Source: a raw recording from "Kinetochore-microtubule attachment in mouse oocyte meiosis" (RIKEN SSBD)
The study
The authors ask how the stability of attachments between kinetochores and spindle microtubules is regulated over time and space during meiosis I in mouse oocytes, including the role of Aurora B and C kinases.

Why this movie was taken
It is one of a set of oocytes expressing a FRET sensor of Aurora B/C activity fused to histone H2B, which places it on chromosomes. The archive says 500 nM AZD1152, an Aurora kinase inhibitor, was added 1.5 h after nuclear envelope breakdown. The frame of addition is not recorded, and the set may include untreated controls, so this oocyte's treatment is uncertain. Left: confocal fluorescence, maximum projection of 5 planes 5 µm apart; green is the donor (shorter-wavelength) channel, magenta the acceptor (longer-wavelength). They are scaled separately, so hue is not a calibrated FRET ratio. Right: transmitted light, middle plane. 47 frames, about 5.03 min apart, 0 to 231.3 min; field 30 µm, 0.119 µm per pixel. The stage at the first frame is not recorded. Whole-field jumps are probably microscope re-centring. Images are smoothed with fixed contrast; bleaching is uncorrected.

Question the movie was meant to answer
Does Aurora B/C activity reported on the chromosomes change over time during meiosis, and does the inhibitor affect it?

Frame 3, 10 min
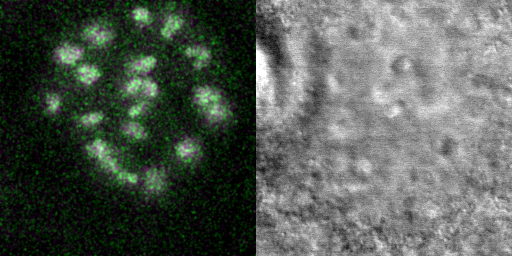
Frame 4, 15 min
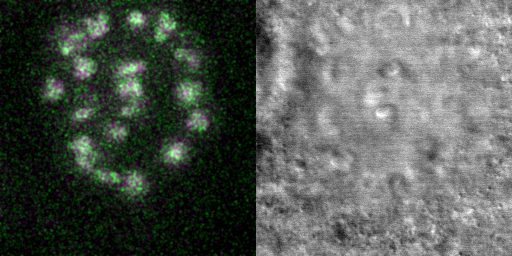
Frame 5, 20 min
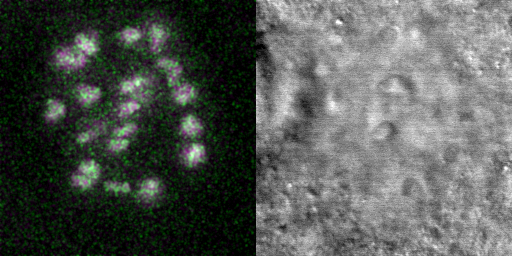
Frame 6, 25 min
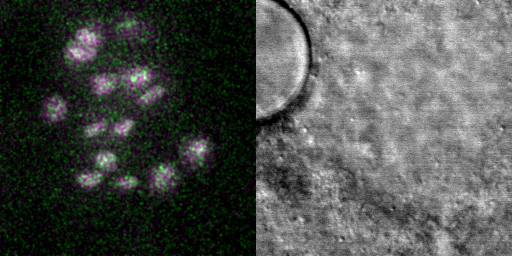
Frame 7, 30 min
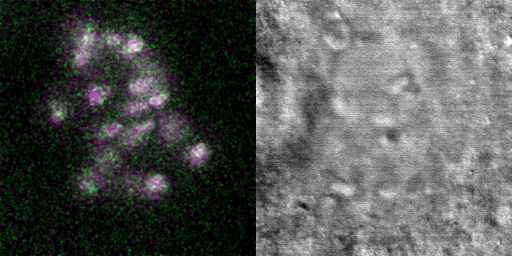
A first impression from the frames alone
Sensor ratio doubles as a slow, uniform ramp in one oocyte, not a step. Seen: the acceptor-to-donor ratio rises over about 40 min with the donor falling and the acceptor rising, then stays flat; three other oocytes of the set show at most about 10%. Known: the usual sensor design gains FRET when dephosphorylated. Inference: either the drug entered slowly or phosphatase removal of the mark was slow, and the start of the ramp may mark the unrecorded addition. The scattered, plate-free chromosomes at 0 min do not settle whether filming began near envelope breakdown or about 1.5 h later.

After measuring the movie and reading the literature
Aurora sensor signal switches over half an hour
In one of four filmed mouse eggs a chromosome-bound Aurora sensor moved smoothly over about half an hour from the level held by two others to near the level of the fourth, as expected if an Aurora inhibitor started to act near the beginning of the film, although which eggs received the drug is not recorded.

The cause cannot be proved here: treatment, addition frame and a mutant-sensor control are all missing. What can be shown is a change of sensor state in 1 of 4 oocytes.

The sensor sits on histone H2B and reports the balance of Aurora B/C and phosphatases on chromosomes. In L15 acceptor rises 38% and donor falls 36%, doubling the ratio. Half the change is reached at 23 min and 10-90% takes about 28 min. A step fits poorly, while logistic, delayed exponential and straight ramp are nearly equal. Bright in-focus and dim pixels change by the same factor (2.05 and 2.11), so the maximum projection did not produce it. Bleaching cannot raise acceptor while donor falls. Chromosome blobs change together; an onset spread above about 3 min would probably have been seen. Some frames in mid-ramp are shifted and show fewer chromosomes.

The other three first look like non-responders, but each movie was scaled separately. Calibrated by shot noise, L8 and L4 stay at L15's starting level and L21 begins near its final level. Four analysis settings and a separate background calibration give the same grouping, though not the same absolute values. This corrects the first reader: L21's small rise probably reflects a sensor already mostly dephosphorylated.

Division agrees in small numbers: 2 of 2 high oocytes begin polar body extrusion with stretched or unequal chromatin; 2 of 2 low ones show no anaphase in the frames viewed. L4 gathers its chromosomes without a ratio change, which argues against natural decline.

Three results go against a simple story. L21's tail is slower than L15's (52 against 15.5 min). L8 starts plate-like and loses its arrangement, so it is a poor matched control. Lamp correlations do not prove simultaneous filming.

The best reading is inhibitor acting within roughly the first ten minutes, then sensor dephosphorylation (about 0.8). Drug entry, pro-drug conversion if that form was used, kinase shutoff and phosphatase speed are all untested.

The nearest opened work, PMC4798973, already shows this H2B sensor responding to inhibitor in HeLa cells, and the file name suggests Figure S6C plots the oocyte version. The paper itself could not be found. What remains is one time course, and a likely treatment assignment for four deposited movies.

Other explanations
(a) Natural fall of Aurora B/C activity in prometaphase without drug, about 0.11. For: the start stage is unknown and only one low oocyte (L4) is similar in arrangement. Against: L4 starts with scattered chromosomes, gathers them and stays low for 231 min.
(b) Acceptor maturation or change in sensor expression, about 0.05. For: it too could raise acceptor and lower donor. Against: L8 gains 12-17% signal at constant ratio; L15 moves between two levels also held by other oocytes. Not excluded without a mutant sensor.
(c) Laser, detector or display change, about 0.02. Contrast is fixed within a movie and noise slopes in L15 are stable. Lamp correlations suggest but do not prove simultaneous filming (2 of 6 pairs clearly above all shifted controls).
(d) Projection, focus, bleaching or drift, about 0.02. The fold change is 2.05 in the brightest 20% and 2.11 in the dimmest 30% of chromosome pixels. Acceptor rises as donor falls.
(e) L21 untreated or unresponsive: disfavoured by its high level from the start.

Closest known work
Nearest opened: PMC4798973 (keyword passages). HeLa cells with the H2B-targeted Aurora B FRET sensor; the ratio rises when dephosphorylated, cells were filmed after a change in ZM447439, and high and low states exist. Same: sensor type, direction, response to inhibitor. Differs: mitotic cells, another drug, many cells. I did not obtain its time constant, so whether 28 min is slow by comparison is untested.
PMC4685510 (passages): AZD1152 is a pro-drug of AZD1152-HQPA, the form usually used on cells; Aurora inhibitors in general have rapid onset. No FRET passage found.
PMC7363986 (passages): mouse oocytes, Aurora B/C read by pS55-Hec1 staining, cites the source study.
PMC11442388 (not opened; abstract): Aurora B/C in meiosis II.
Left as new: only the single-oocyte time course in meiosis I, and possibly not even that if Figure S6C plots it. Searches 22, 23 and 27 found no other such measurement.

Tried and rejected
Raw ratios across movies: rejected, scaling differs; replaced by noise and background calibration. Wave or gradient between chromosomes: none found; the method would see an injected spread of about 3 min or more. Core against edge: no consistent difference during the ramp. Projection as cause: rejected. Back-dating L21's drug exposure (25 min with L15's tau): rejected, its tau differs. Proof of simultaneous filming: inconclusive. Choice of kinetic law: not resolved. The 1.6-min synchrony limit: withdrawn for about 3 min.

